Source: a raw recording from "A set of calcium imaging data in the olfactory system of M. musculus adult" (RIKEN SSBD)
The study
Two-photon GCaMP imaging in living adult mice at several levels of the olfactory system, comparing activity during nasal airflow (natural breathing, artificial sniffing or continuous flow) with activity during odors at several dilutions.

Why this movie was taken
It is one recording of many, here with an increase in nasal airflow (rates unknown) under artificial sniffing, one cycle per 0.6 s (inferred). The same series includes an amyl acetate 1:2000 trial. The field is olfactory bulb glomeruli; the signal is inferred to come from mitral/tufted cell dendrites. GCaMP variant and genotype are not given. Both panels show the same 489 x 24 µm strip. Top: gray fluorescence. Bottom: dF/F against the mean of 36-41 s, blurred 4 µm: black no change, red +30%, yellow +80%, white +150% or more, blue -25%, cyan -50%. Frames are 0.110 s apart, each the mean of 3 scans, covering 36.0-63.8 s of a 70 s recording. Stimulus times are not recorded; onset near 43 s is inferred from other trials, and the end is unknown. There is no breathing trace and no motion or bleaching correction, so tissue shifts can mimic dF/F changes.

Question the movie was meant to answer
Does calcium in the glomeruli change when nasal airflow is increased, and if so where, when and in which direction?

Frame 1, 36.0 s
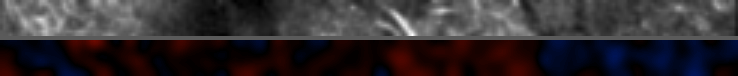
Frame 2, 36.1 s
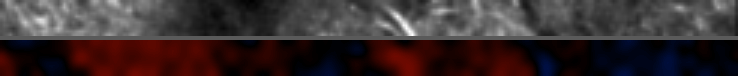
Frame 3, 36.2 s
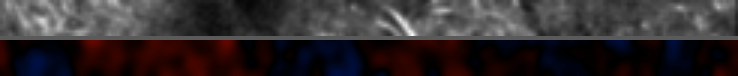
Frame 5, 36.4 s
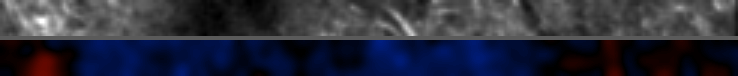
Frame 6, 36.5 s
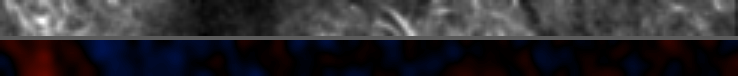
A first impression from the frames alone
Gap-side neuropil keeps its own early sniff phase, at rest and during stronger flow. The notes treat this tissue as part of 'the middle' and say only that it led the onset and then followed sniffs weakly. Seen in the sheets: before the flow change it is at or below its mean when tissue on both sides is above its mean (36.1, 36.2, 36.8 and 41.5 s). It tends to be relatively higher when they are low (38.3 and 40.0 s). It rises first at 43.1 s. Later it is low while the bright end and focus are high (44.7, 47.1, 49.4 s), and raised while they sag (47.9, 50.3 and 55.0 s). Inference: this is one glomerulus or subregion whose sensory input arrives earlier in the sniff, so its apparent lead at 43.1 s would be its ordinary phase made larger by stronger flow. A stable phase from rest into stimulation would mean flow scales a pre-existing timing map instead of creating one. The baseline differences are only a few percent and the sheets sample few frames per cycle, so early phase and antiphase are not yet separated.

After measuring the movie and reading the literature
Stronger airflow makes one bulb patch peak early
In the one flow trial available, a patch of mouse olfactory bulb about 50 µm wide pulses weakly and in step with part of its surroundings at rest, then peaks about a tenth of a second ahead of them in each sniff while airflow is thought to be raised; it did not do this in the one odor trial of the same tissue.

Missing tests first: there is one flow trial, no airflow trace and no second flow rate, so cause and repetition are untested. The claim concerns one patch.

The first reader proposed that neuropil beside the dark gap keeps an early sniff phase at rest and under stronger flow, so that flow only scales an existing timing map. The early phase is there during flow; a comparable one is not there at rest.

Nearly all the strip pulses with the sniff at 1.66 Hz. At rest the patch pulses by 4%, against 11-12% in the focus and bright end, in step with the focus: +3 ms [-21,+32], and 0 ms [-13,+15] in the odor trial. Like the focus, it is about 45 ms ahead of the bright end, which is the part of the reader's view that survives. The equally weak dim end is plainly offset by about 200 ms, and an injected 2% early component would have been seen, though 1% would not. The reader's resting frames mostly show a weak pulse beside strong ones.

With flow the patch runs about 100 ms ahead of the focus: over 50 ms ahead in 8 of 9 two-cycle windows, against 1 of 5 at rest and 0 of 9 during odor. About 80 ms is the patch moving earlier; the rest is other tissue moving later. Only 4 of 32 windows along the strip advance over 60 ms, all adjacent. At the single onset its half-rise leads the focus and bright end by 70-110 ms, at most one frame, compatible with its phase in flow.

The projection could not easily produce this: simulated three-scan means recover the lag within 1 ms, SD 10 ms; fitted motion is about 0.03 µm and its removal changes little. Light from the gap would delay the patch.

The component in step with the focus stays at 3-4% while the early component rises from about 0 to 6%. Inferred: stronger flow recruits an early input here, on top of a resting signal that may be largely neighbours' light. Against a wholly new input, early components of about 1% also appear after flow and after odor. A phase advance of one signal, or inhibition trimming late activity, remains possible.

Nearest paper opened: PMC3027679, where deodorised flow rate alters mitral/tufted respiratory patterns without a pooled phase change. What is left is one patch advancing while adjacent tissue does not. The likely source, Iwata et al. 2017, was not readable and may plot this recording. Decisive next: repeated trials at several flow rates, fixed sniff period, recorded airflow.

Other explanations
(a) First reader's stable phase scaled by flow. Against: lag to F goes from +3 to -107 ms, lag to B from -46 to -156 ms. For: G is ahead of B at rest, and weak early components occur after both stimuli. A masked resting component up to about 1% (about 2% against the flanks) is open; it would have to grow about 6-fold or more while F grows 11.6 to 15.3%. Subtracting 0-30% of F as spill gives no early rest phase, but at 30-45% the residual (0.6-1.1%) is uninformative. Likelihood 0.18.
(b) One resting signal whose phase advances with flow. Fits the lag; does not by itself explain the constant in-phase part. Untested. Likelihood 0.2.
(c) Inhibition or adaptation cutting late activity in G, perhaps opposed to E1 (correlation -0.78 and -0.70 in flow). Untested; overlaps the main account. Likelihood 0.15.
(d) Out-of-focus light from the gap or B causing the lead. Wrong sign: both lag F by 40-50 ms. Likelihood 0.02; as a contributor to the resting phase, about 0.5.
(e) Motion, sampling or display. Against: checks. Likelihood 0.03.

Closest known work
Nearest: PMC3027679 (Courtiol 2011, passages read). Same: deodorised air at several flow rates changes mitral/tufted activity and respiratory pattern. Differs: rat spikes, pooled cells with no significant difference in respiratory distribution between flow rates, no neighbouring glomeruli compared. Left as new relative to it: one patch moving early while adjacent tissue does not, 1 trial.
PMC6306510 (2018, passages read): faster inhalation shortens latency in odor-responsive and unresponsive mitral/tufted cells; a general shift, not one patch.
PMC7378796 (2020, passages read): sniff-locked phases by brain state; cites Iwata for phase advance with frequency.
PMC3398873 (2012, passages read): flow rate sets the tonic and inspiration volume the phasic dye signal; no phase comparison between glomeruli seen.
PMC6597857 (2019, passages read): 9.5% of superficial tufted (22/231) and 0/89 mitral cells respond to clean-air inhalation.
PMC13116878 (2026, passages read): glomerulus-specific basal activity depends on airflow; no phase seen.

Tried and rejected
A check failed on an array-shape slip; rerun as a check. Gap light as the source of the lead: wrong sign. Motion: sniff-locked displacement fitted in G at most 0.15 px (about 0.03 µm); gain regression changes lag by a few ms. Trend order 1-5: rest +3 to +7, plateau -105 to -109 ms. Rest epoch edges varied: -1 to +36 ms. Three-scan averaging and 0.11 s sampling: simulated lags of 0, -50, -107 ms are recovered within 1 ms, SD about 10 ms. Second harmonic small, mostly at most 1%. Positive control: E1, as weak as G at rest (4.4%), is found 204 ms off F.
Measured and against the account: G leads B by about 45 ms at rest; E1 and B also change phase (E1-F +45 [11,77] early; in the odor trial B-F goes from +40 to +98); all but G drift 19-67 ms later on the sniff clock in flow; post-stimulus early components in both trials. Cannot be run: second flow trial, other flow rates, airflow-referenced phase.

